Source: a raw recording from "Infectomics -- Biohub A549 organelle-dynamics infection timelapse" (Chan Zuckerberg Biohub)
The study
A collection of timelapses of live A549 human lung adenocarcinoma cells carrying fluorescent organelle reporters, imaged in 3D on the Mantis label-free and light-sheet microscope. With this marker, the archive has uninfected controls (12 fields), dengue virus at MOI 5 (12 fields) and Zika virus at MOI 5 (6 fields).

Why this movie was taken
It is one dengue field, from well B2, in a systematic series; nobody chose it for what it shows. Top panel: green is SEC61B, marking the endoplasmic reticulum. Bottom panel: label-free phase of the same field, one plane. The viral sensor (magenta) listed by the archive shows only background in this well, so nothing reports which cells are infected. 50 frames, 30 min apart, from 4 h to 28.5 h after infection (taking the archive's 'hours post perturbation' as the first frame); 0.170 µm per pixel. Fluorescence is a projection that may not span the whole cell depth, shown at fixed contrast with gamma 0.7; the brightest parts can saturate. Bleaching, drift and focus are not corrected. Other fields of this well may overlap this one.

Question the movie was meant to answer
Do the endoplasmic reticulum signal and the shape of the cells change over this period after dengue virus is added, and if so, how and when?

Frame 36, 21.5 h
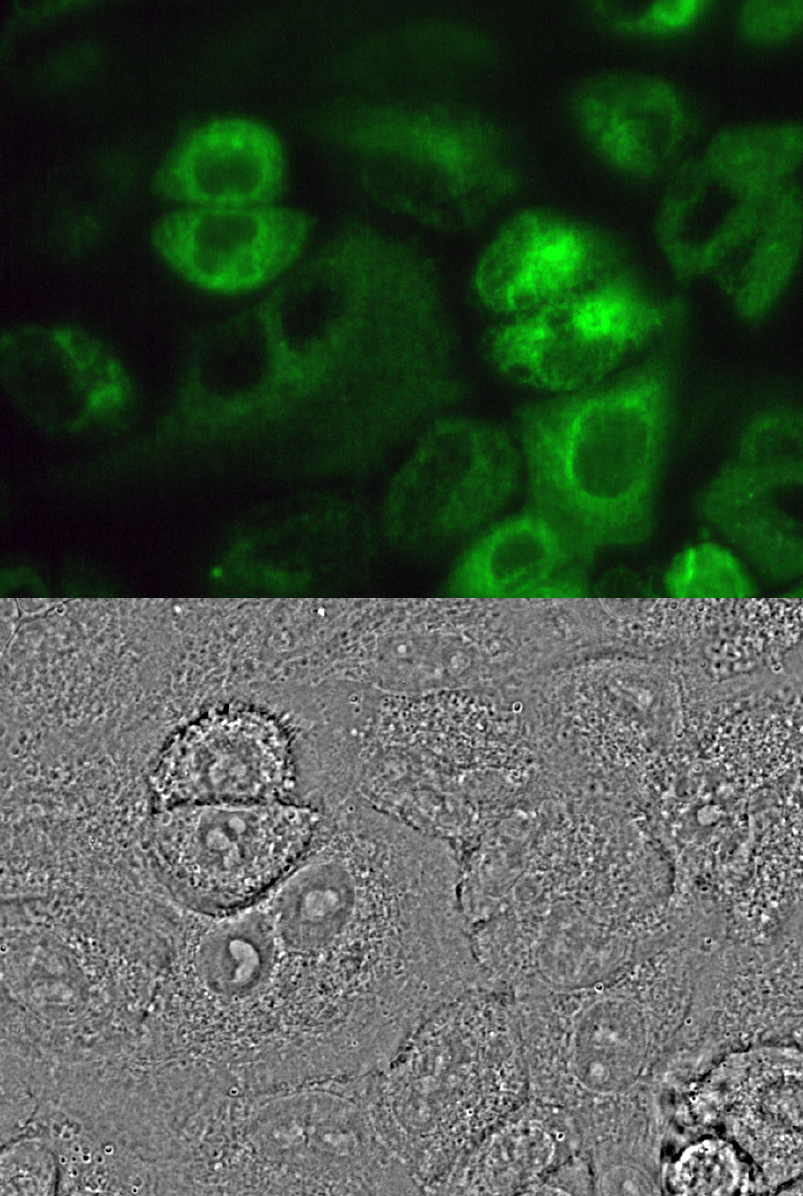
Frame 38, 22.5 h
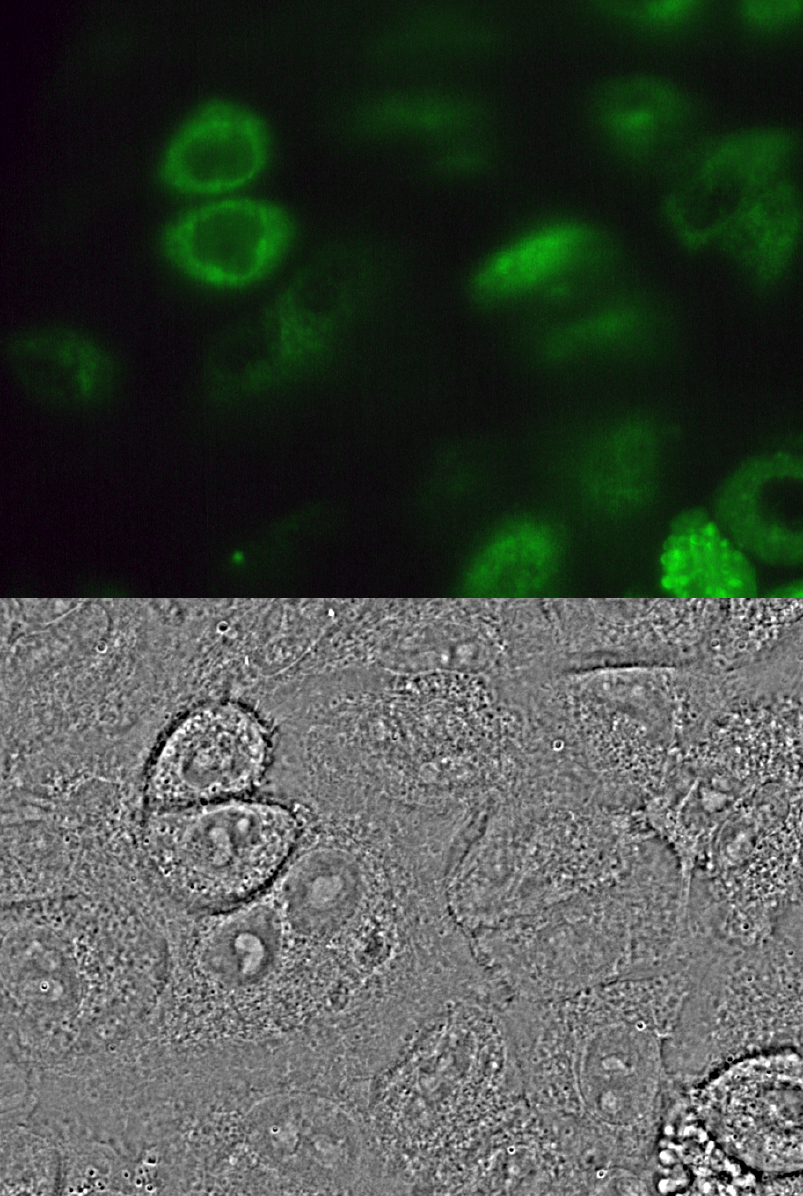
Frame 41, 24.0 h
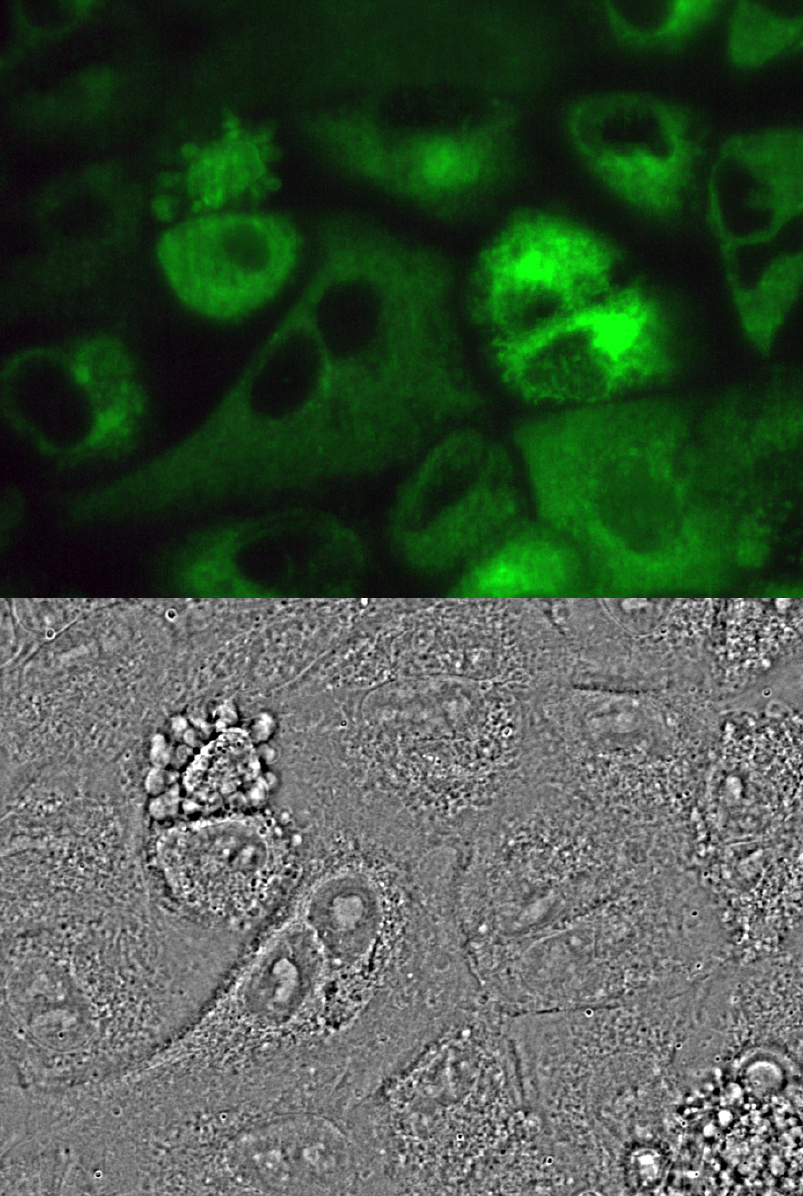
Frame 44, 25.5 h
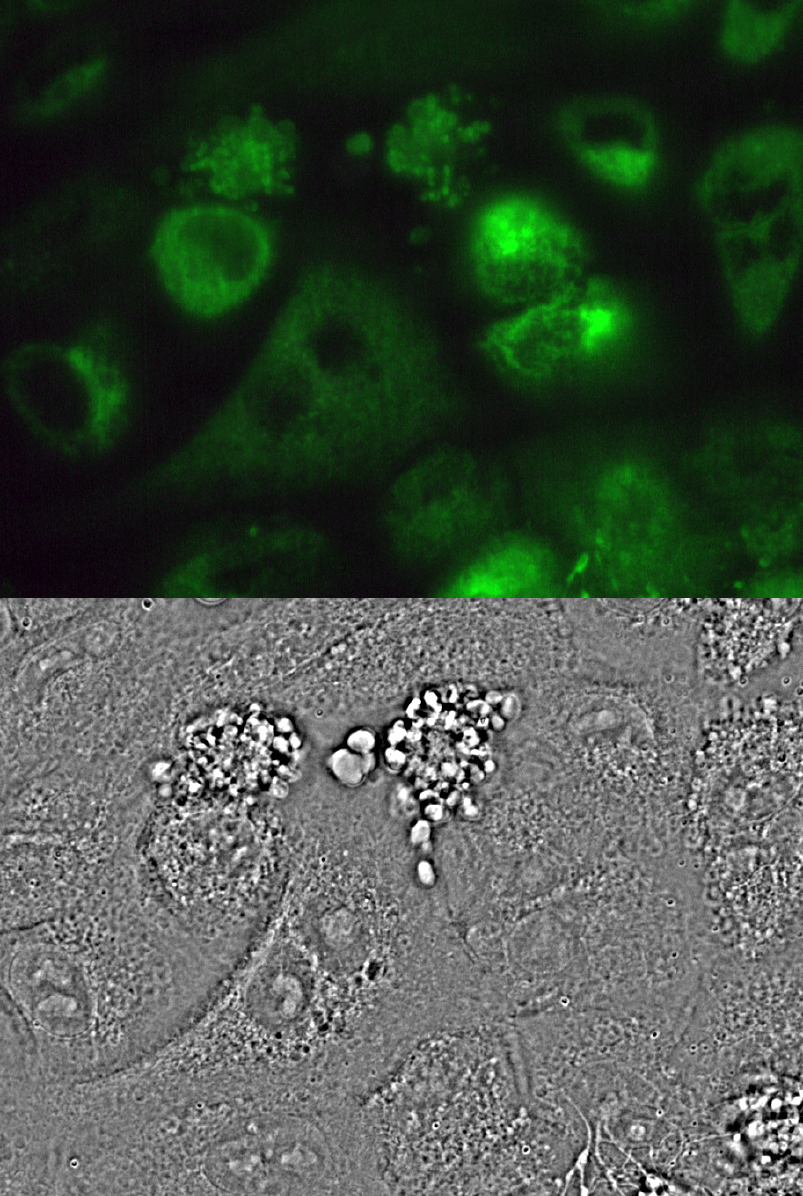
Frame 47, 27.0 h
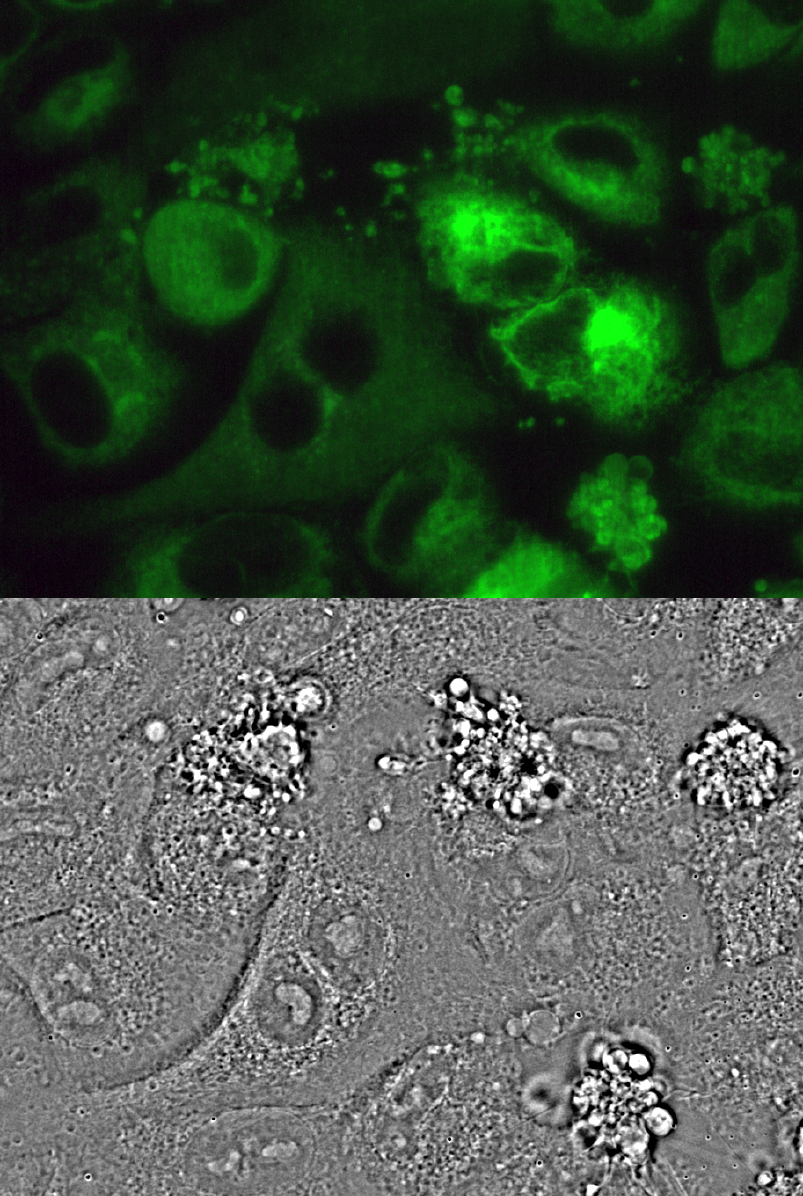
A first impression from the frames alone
Late fall in SEC61B signal that does not recover, seen in the infected well but not the control well. Seen: survivors keep nuclear rims and a reticular ER, but after the 22.5 h depth dip their SEC61B never returns to its 19 h level. Even the pair that was saturated earlier is mostly unsaturated at 28.5 h. Measured in the notes: median 37-43% of the 19 h level in three dengue fields, against 80-100% in three controls, so simple bleaching is unlikely. Inference: survivors may lose translocon reporter through translational repression, membrane turnover (ER-phagy or degradation) or dilution as cells spread. If so, the ER changes in amount before it changes in layout. Gaps left by dead cells and a different sampled depth between wells are the main alternatives.

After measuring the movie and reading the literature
Late dimming: lost cells, focus, little else shown
After dengue virus is added the picture of the cells' internal membrane network darkens late on, but 16 tracked dengue-well cells did not dim detectably more than 11 control cells, so cell death, cell retraction and focus drift probably explain most of it.

The first reader saw SEC61B darken after 19 h in dengue well B2 and inferred that surviving cells lose ER reporter.

The test that claim most needs, depth-integrated signal per cell, cannot be run: only a projection of limited depth is available. A substitute came out without a detectable difference. Taking each hand-placed cell at its best plane, 16 dengue-well cells kept a median 0.85 of their 19 h signal and 11 control cells 0.88 (p=0.29; main 0.97, B2_002000 0.76, C4 0.88). The sample is small, and 8 of 16 dengue cells against 3 of 11 controls fell below 0.85, so a modest loss is not excluded.

The field-level darkening is real. The median at 28.5 h is 0.43, 0.35 and 0.49 of 19 h in three dengue fields from two wells and 0.55 in Zika, against 0.95 and 0.80 in controls, which argues against plain bleaching. But 19 h is a crest and 28.5 h a trough of a fluctuation in signal shared across wells, inferred to be depth. At the last crest, 27 h, the dengue values are 0.59, 0.66 and 0.81. The final 1.5 h removes a further 27-47% of the dengue medians with almost no change in lit-pixel brightness, and ER texture then lies over nuclei: this looks like a change of plane. The monolayer also opens: dead or rounded cells cover 0.11-0.16 of main and C4 late, 0.00-0.04 of controls, and flat cells retract. The bright pair is still near clipping at 27 h.

Evidence against my reading is strongest in the main movie. Its 90th percentile, with debris and very bright cells masked, is 0.62, and its textured region 0.58; Zika's are 0.83 and 0.72. The other B2 field rises from 0.72 to 0.91 once masked, equal to the lower control, though its tracked cells read 0.76; C4 reads 1.07. Simulated uniform 30% dimming also resembles main in lit area and lit-pixel median.

So death, retraction and sampled depth are the preferred cause (about 70%). The projection, and averaging over gaps, could have produced the field result. Depth differences between wells are inferred; any molecular mechanism is untested.

No paper accompanies the record. The nearest study opened, PMC9640912, reports perinuclear ER signal rising in dengue-infected U2OS cells. Dengue represses host translation, also in A549 (PMC5225315), so reporter run-down is conceivable; suppression of reticulophagy by NS2B3 (PMC13392929) speaks against ER-phagy. Nothing new is established.

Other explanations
1) Modest real reporter loss in some surviving cells (translation repression, dilution, turnover), about 20%. For: 8 of 16 dengue vs 3 of 11 control cells below 0.85; main p90 0.62; Zika p90 0.83. Against: pooled 0.85 vs 0.88, p=0.29; main's six cells have best-plane median 0.97; C4 masked p90 1.07; control B1_000000 cells at 0.82. Mechanism wholly untested.
2) Depth or illumination difference between wells with no virus effect at all, about 7%. For: shared dips. Against as sole cause: death and retraction are visible in phase.
3) Simple bleaching, under 3% as the cause of the difference: controls keep 0.80-0.95. Control bright cells did fade earlier (p98 at 4 h 1.45-1.66 times 19 h).
4) ER-phagy specifically: a small part of rival 1; nothing measured tests it, and reviewed work says NS2B3 suppresses reticulophagy.

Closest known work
PMC9640912 (opened, passages) is nearest: live ER reporter in DENV-infected U2OS cells. Same: per-cell ER intensity over about 20 h of dengue infection. Differs: KDEL luminal marker, and perinuclear ER signal rises (Figure 8A caption/text suggests it is plotted); no late fall in a translocon reporter in the passages read.
PMC5225315 (opened, passages): DENV represses host translation from 18 h in Huh7, similar repression in A549; possible mechanism for rival 1, but in the passages read no SEC61B or ER amount.
PMC13392929 (opened, passages): review; NS2B3 cleavage of FAM134B suppresses reticulophagy and preserves ER.
PMC10653888 (not opened, abstract at): translation arrest after DENV4, not ZIKV.
Left as new: nothing established; only the untested possibility of a modest SEC61B decline.

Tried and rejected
Field median alone: mixes cover, depth and brightness. Lit-pixel median: truncated by its threshold (uniform halving reads as 0.67-0.80). Unmasked p90: detects simulated dimming exactly, but depends on a few very bright cells and debris; after masking, B2_002000 moved from 0.72 to 0.91. Phase-texture mask: also labels rounded living cells, so only trends used. Small hand-placed discs: position-sensitive (main cell H read 0.26 at 24.5 h); discs overlaid only for the dengue fields. The 45 px discs were not overlaid, may include neighbours, and their positions were interpolated between three frames at a check. High-frequency index as focus measure: raised by debris.

